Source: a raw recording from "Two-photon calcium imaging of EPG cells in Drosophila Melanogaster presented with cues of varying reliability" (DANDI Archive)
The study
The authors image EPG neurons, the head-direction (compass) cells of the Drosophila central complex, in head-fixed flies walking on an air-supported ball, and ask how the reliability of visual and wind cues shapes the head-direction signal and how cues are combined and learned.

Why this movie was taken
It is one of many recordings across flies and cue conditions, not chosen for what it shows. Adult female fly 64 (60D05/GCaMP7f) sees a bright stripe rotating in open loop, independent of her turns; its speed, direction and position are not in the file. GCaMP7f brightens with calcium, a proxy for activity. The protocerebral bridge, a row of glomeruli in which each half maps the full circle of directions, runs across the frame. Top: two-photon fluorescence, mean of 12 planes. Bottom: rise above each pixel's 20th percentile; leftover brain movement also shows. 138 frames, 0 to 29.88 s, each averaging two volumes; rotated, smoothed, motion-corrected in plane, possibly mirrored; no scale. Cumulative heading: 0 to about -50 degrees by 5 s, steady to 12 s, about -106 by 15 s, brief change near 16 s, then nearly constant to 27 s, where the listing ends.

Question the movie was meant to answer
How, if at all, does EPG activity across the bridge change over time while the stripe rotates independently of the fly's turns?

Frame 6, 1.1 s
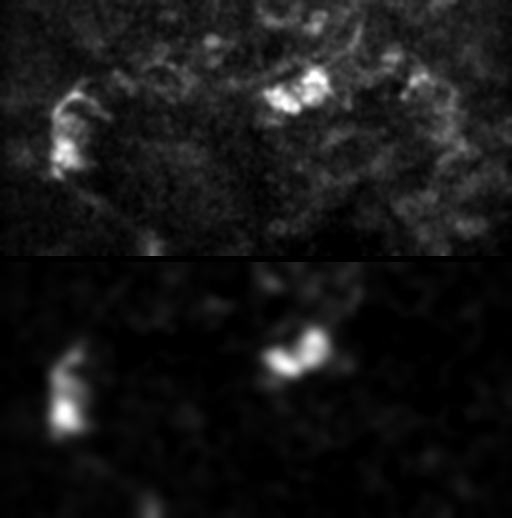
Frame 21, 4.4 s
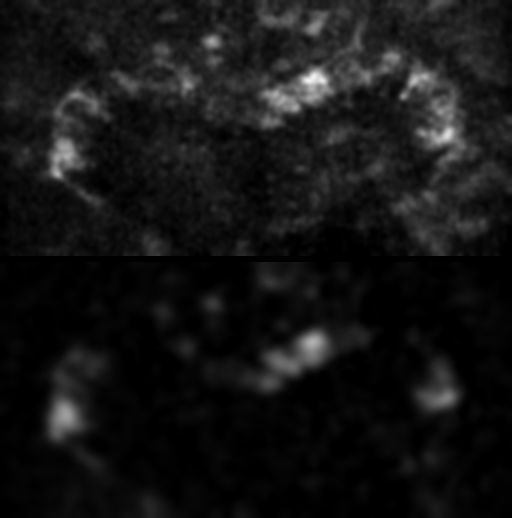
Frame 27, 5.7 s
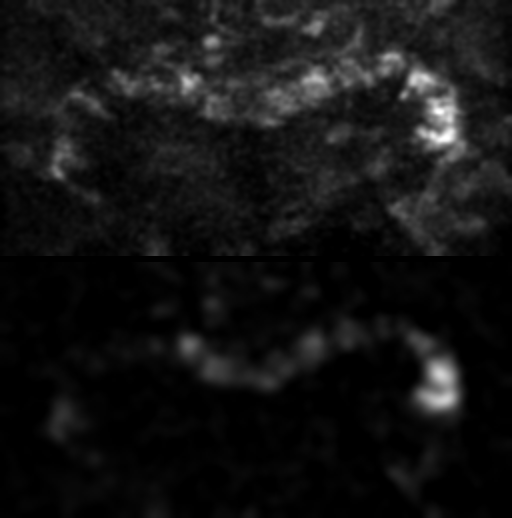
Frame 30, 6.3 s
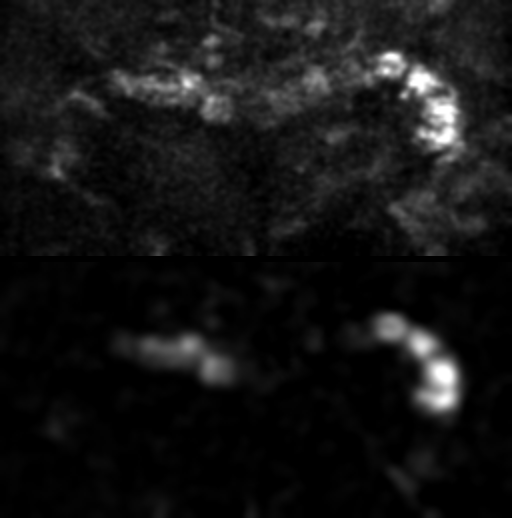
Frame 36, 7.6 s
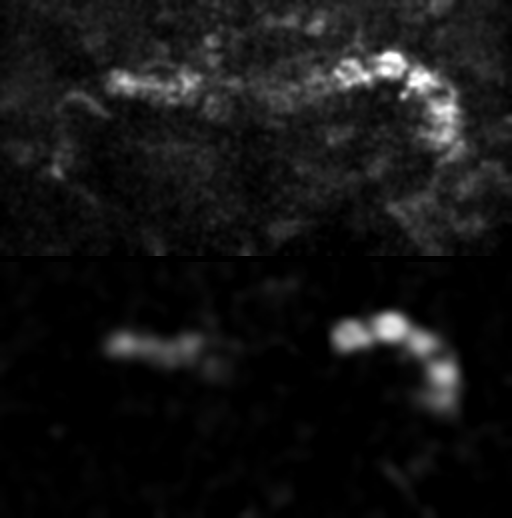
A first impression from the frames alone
The first crossing looks like two competing bumps and a jump; the later two crossings are contiguous. Seen: at 4.1 to 5.0 s EPG activity in the stronger half has two peaks. One is about three to four glomeruli out from the midline and spreads backward. The other is at the outer end. The innermost glomeruli, which lie between them on the ring, are dimmer than either. The dimmer half also shows signal spreading behind its old outer patch while an inner spot appears. In crossings two (14.4 to 15.5 s) and three (26.4 to 27.3 s) the old patch has already moved into the innermost glomeruli, next to the outer end on the ring, and does not spread backward. Inference: in the first lap two sites well over 90 degrees apart were briefly co-active and the winner switched, while later laps slid or broadened across neighbours. Ring attractor theory allows both modes, depending on how far the input is from the bump. Seeing both in one fly at the same ring location would be a useful test of that idea.

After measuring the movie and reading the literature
Lagging fly compass signal weakens, spreads, then catches up
In one of three laps, while the fly's compass activity seemed to trail a turning stripe by about 70 to 90 degrees, it weakened and spread into what may be two patches for about a second before catching up; on the other two laps it stayed in one piece.

Two needed tests could not be run: the stripe's own trace is missing, and no other slow block or fly was supplied. The cause is therefore untested.

The compass neurons carry one patch of activity around a ring of directions, shown twice in the bridge. The first reader saw it split and jump at the first crossing but slide at the next two. I scaled 16 glomeruli individually and merged the halves.

Seen: 1 of 3 crossings differs. Ring coherence falls to 0.20 at 4.8 s, the clip minimum in 12 of 12 analysis variants, against 0.50 and 0.36. Glomeruli behind the old patch brighten in both halves together (R4 0.13 to 0.30, L5 0.05 to 0.21, noise about 0.03) and stay dark in the other crossings. A limited two-patch fit picks frames 21-24 only, but its limits were chosen after looking. The innermost glomerulus is not dim once scaled, and the trough beside it vanishes under dF/F scaling. 'Broad and weak' is firm; 'two peaks' is not.

After 8 s the patch travels at 30.4 degrees per second, matching a stripe speed in the Methods. With that line standing in for the stripe, the patch starts level, trails by 67 to about 90 degrees at 4-5 s, and is about 20 behind at 6 s; before the later crossings it trails by about 10-20.

Against lag as the cause: in the same fly's faster movie the patch splits in 8 of 8 passages at overlapping ring places, with lag unmeasured. Offsets of 41-49 degrees at 7 and 19 s gave no split, and crossing 3 had less lag but lower coherence than crossing 2. A fixed uneven place in this fly's map or arena remains possible.

Could the processing make it? Averaging two volumes spans 0.22 s, too short for an event of about 1 s. The 12-plane mean can mix depths, and slow drift occurred over 0-6 s, but crossing 2 had similar background without splitting, and ring-matched changes in both halves argue against drift. A 30-s excerpt sets each glomerulus's scale, which affects the trough but not the coherence minimum or the backward rise. The excerpt also hides what came before time zero.

The nearest opened paper, PMC5306390, already lists sliding or jumping when a stimulus moves; PMC11365315 models a mismatch threshold. The source text I could read does not describe the split; its Extended Data Fig. 7 was unavailable. What is left as new is one example, in one fly, of both modes under a smoothly moving cue.

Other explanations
1. Broadening of one bump moving fast, no second site. For: R1 and L1 stay bright between; no trough with dF/F; crossing 3 is graded. Against: R2 and L7 fall while R4, L5 and L6 rise, in both halves. About 0.35, not excluded.

2. A fixed uneven place in this fly's map or arena splits the bump. For: 8 of 8 passages split in the same fly's faster movie at overlapping ring positions; a missing arena panel and taped back; quick R3-to-R4 hops at 10.2 and 22.2 s. Against: 2 of 3 crossings here do not split. About 0.3, as main or contributing cause.

3. Stripe started late or was repositioned, so the bump was not lagging a moving stripe. For: no trace; slow early bump (-10 deg/s); first-frame brain motion. Against: the bump at 0-1 s already fits the later line. About 0.2; still a mismatch with catch-up.

4. Calcium decay or two-volume averaging after an instant jump. Against: about 0.8-1 s duration and rises behind the old patch. About 0.07.

5. Brain motion or z drift under the 12-plane mean. Against: ring-matched changes in both halves; crossing 2 had similar background. About 0.07.

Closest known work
Nearest opened: PMC5306390 (passages). Spiking model of the bridge; its abstract lists sliding or jumping between positions when a stimulus moves, and locking onto one of two competitors, as dynamics seen in the fly ellipsoid body. Same: slide versus jump in this ring. Differs: no recording of one fly's bridge doing both at one place under a steadily turning stripe. That single example is all that is left as new.

PMC11365315 (passages): ring-attractor model, averages small conflicts and goes winner-take-all above about 1.4 rad (80 deg). Same: mode depends on mismatch. Differs: simulation, sustained cues.

PMC10060160 (passages): mouse head-direction cells; after a 90 deg cue shift reset speed covaries with network gain. Differs: species, step shift.

PMC12321575 (passages): source; 120 deg cue shifts, no two-site description found.

Not openable: PMC4704792, PMC8115876, PMC7753972. Kim et al. 2017 (Science), recalled as the direct jump-versus-flow test, is cited by the source; not opened, a lead only.

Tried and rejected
Masked registration returned exact zeros because the fixed mask dominated; replaced by windowed cross-correlation with a planted shift. BIC alone rejected, as it fires on flat-topped bumps. Second-harmonic test: 0 frames here, fires on most laps of the fast movie; insensitive at this separation. 'Darker innermost glomeruli' rejected after per-glomerulus scaling. 'Slow R3 decay is special' rejected, since other laps are as slow. 'Splitting needs lap-one conditions' rejected by rec_15982069. Searches for transient double bumps under a rotating stripe found none.

